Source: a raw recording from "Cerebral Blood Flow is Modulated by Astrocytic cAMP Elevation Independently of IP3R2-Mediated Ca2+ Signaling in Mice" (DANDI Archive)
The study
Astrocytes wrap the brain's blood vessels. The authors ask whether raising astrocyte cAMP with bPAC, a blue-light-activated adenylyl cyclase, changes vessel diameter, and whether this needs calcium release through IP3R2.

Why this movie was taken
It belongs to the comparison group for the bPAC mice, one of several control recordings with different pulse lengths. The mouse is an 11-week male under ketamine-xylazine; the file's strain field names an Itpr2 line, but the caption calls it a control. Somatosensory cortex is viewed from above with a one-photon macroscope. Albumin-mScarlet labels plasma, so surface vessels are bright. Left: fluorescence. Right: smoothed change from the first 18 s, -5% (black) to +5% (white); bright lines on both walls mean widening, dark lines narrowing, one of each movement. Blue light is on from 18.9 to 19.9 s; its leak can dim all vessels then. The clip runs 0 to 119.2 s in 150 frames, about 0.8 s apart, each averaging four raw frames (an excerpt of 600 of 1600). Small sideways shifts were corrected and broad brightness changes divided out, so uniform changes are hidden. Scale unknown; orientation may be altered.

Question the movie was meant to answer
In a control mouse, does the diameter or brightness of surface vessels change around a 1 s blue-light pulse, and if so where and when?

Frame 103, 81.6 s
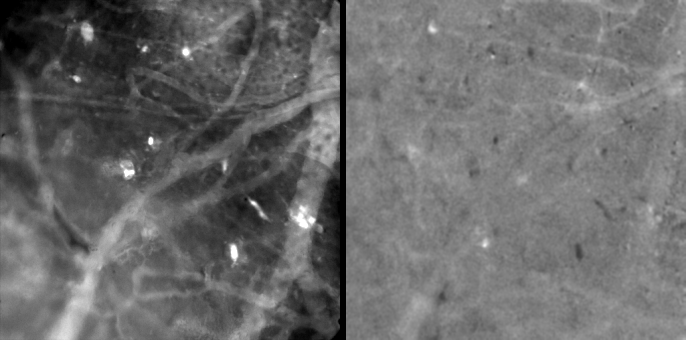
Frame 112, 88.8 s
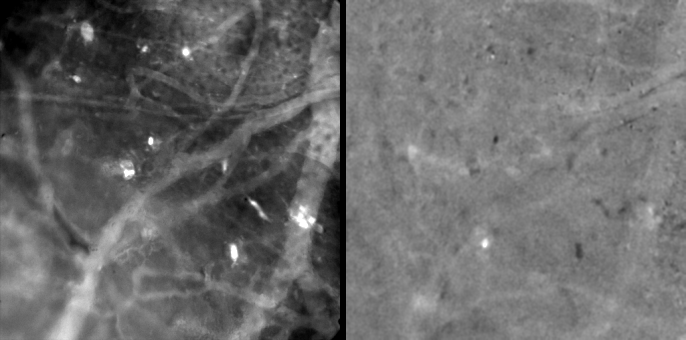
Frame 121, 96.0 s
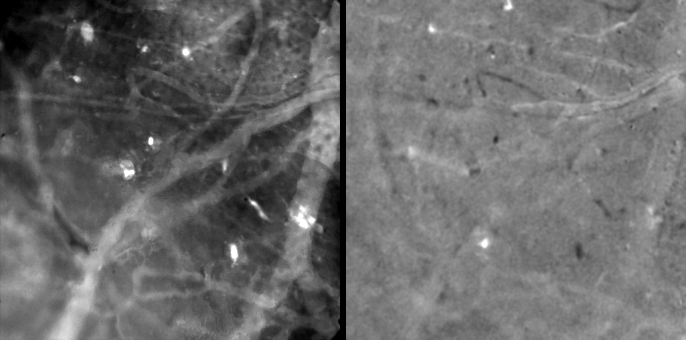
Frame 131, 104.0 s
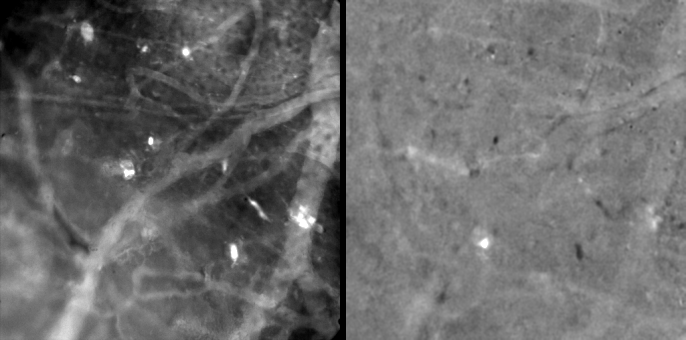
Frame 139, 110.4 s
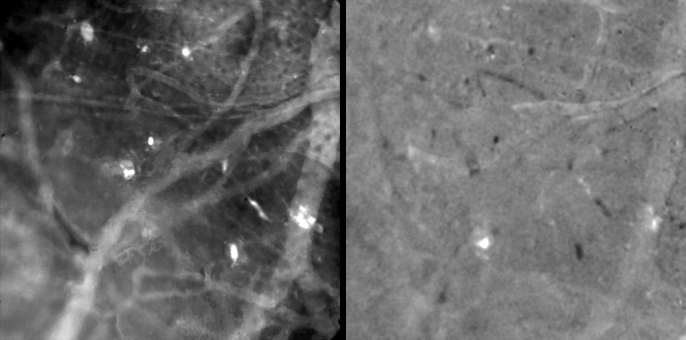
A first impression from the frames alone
A stationary spot of albumin signal appears about 54 s after the pulse, grows to the end and gains a halo. Seen: nothing stands out here early on. A point appears at about 73.6 s, strengthens without moving, and by about 100 s has a diffuse halo and a small satellite patch beside it. Earlier notes measured about 7% gain by the end. Known: plasma swings between red-cell-rich and plasma-rich blood reverse within seconds, whereas this signal only accumulates. Inference: a point microleak of plasma albumin is the leading reading. Others are a capillary stub or microaneurysm filling with stagnant plasma, a platelet or leukocyte plug trapping plasma, or a resident phagocyte taking up or moving tracer into focus. The sudden start long after imaging began suggests a discrete event. One occurrence cannot link it to the blue light.

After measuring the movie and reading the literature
Labelled plasma probably leaks into small superficial spaces
In one control mouse a tiny dark gap suddenly fills with glowing plasma protein, stays filled in a second recording of the same place, and a nearby second spot then lights up and spreads, most likely a small superficial leak related to how the skull was prepared, although the cause was not tested.

The tests that would settle the cause (depth, a second tracer, a macrophage marker, an undrilled mouse) cannot be run on these data. What follows separates what is seen from what is inferred.

Seen. At one point beside the lower trunk, in a dark gap above a mesh of fine vessels, label brightness is flat for 74 s and then climbs to about 9% above baseline, some 60 times the noise. Nothing in the field shifts then, and no dark partner appears. The rise slows with a 26 s time constant, and the core keeps nearly the shape of the gap, widening by about a tenth. Light is gained more where it was darker, which uniform clearing of bone would not do. Four-frame averaging and excerpting cannot produce this; dividing out broad brightness may have shrunk the halo.

Of five other movies opened, one repeats it: the same field, where the spot is already filled and flat for two minutes and a second spot, 28 px away on the edge of a large vessel, lights up at 106 s, gains about 13% and spreads. Diffuse haze appears nearby and partly fades. The other four, all of other fields, show no local gain above 2.0%. Fading features suggest this second movie is later, but 5 of 30 disagree and 8 are undecided.

Inferred. I give 65% to plasma escaping from a bone or dural vessel into spaces in or below the skull. The claim covers two events in one field of one mouse. The first spot alone counts against a freely spreading leak, since its profile is nearly fixed and its rise slows, as the first reader's refutation test asked; it needs the added idea of a bounded pocket. The second event and the haze favour leakage. A blind stub filling with plasma (15%) or a pore becoming wetted (12%) remain open. Preparation injury is the likeliest cause, because the dataset was mostly imaged through thinned skull and a protocol warns of one or two bleeding points per window, but it was not tested. Delays of about 54 s and 87 s after different pulses give no reason to blame the light and cannot exclude it.

The nearest paper, PMC4400075, filmed an abrupt plasma release at a dural site through thinned skull in an infected mouse. New here is only a slower filmed onset in an uninfected control mouse with a pocket that stays filled. The source paper could not be read; its record mentions no leak. The finding is mainly a caution: such pockets could be mistaken for a vascular response.

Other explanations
1. A closed lumen or blind stub filling with plasma, about 15%. For: nearly fixed profile, slowing rise, persistence. Against: gain lies in gaps between the visible fine vessels (r = -0.23, -0.29) and the second event widens to a half-width of 6.4 px. Lumen out of focus cannot be excluded.
2. Wetting of a bone pore or a shrinking bubble, about 12%. For: sharp-edged dark gap that disappears, persistence; a filled pore would also give a negative slope in the first core. Against: the second event adds 13% on an already bright vein and spreads smoothly; uniform clearing is rejected. Texture slope in the 8-14 px halo is 0.995, but the inner-ring slopes of 0.80 and 1.35 disagree in direction and do not decide.
3. Macrophage or other cell taking up tracer or coming into focus, about 5%. Against: no displaced or dark partner, fill of a fixed gap. Not tested with a marker.
4. Platelet or leukocyte plug trapping plasma, about 2%.
5. Drift, focus, saturation, processing, about 1%.

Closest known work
Nearest: PMC4400075, opened in passages. Through thinned skull, 70 kDa dextran plasma was released abruptly at one dural site over about 4 s, with a second release. Same: sudden focal plasma escape in the meninges. Different: trypanosome-infected mouse, two-photon, faster. Left as new: only a slower (tau 26 s) filmed onset in an uninfected control mouse, with a pocket that stays filled and a second event nearby.
PMC5595162, opened in passages: thinning can cause temporary bleeding from diploic and emissary vessels, usually one or two points per field; dural vessels are relatively leaky. Different: during drilling, no kinetics.
PMC3197572, opened in passages: laser-ruptured arteriole, plasma spreads over about 30 s (17 s constant). Different: deliberate, larger, in brain tissue.
PMC4245213, opened in passages: occasional sub-dural haemorrhage from drilling. Different: no filmed onset.
PMC9606131, opened in passages: albumin-fusion plasma labels; no such event in them.

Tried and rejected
Drift at onset: none; dark partner of the core: none; the darkest pixel, (272,109), is about 40 px away and belongs to a separate slow change. Free spread from a point for the first spot: not supported. Uniform optical clearing: rejected in both events. Blue-pulse leak map as a scattering test: uninformative because broad brightness is divided out. Order of the two same-field movies by fading clock: 17 of 30 for later, 5 against, 8 undecided.
Processing: averaging four frames, resizing and excerpting cannot create a rise confined to one 5 px site over 45 s; averaging only blurs onset by about 0.8 s. Dividing out broad brightness could hide or shrink a wide halo, so spread of the first spot may be underestimated, and it hides slow wide leaks in all six movies. Right-panel scaling saturates the core, so its widening there was not used; measurements come from the left panel.

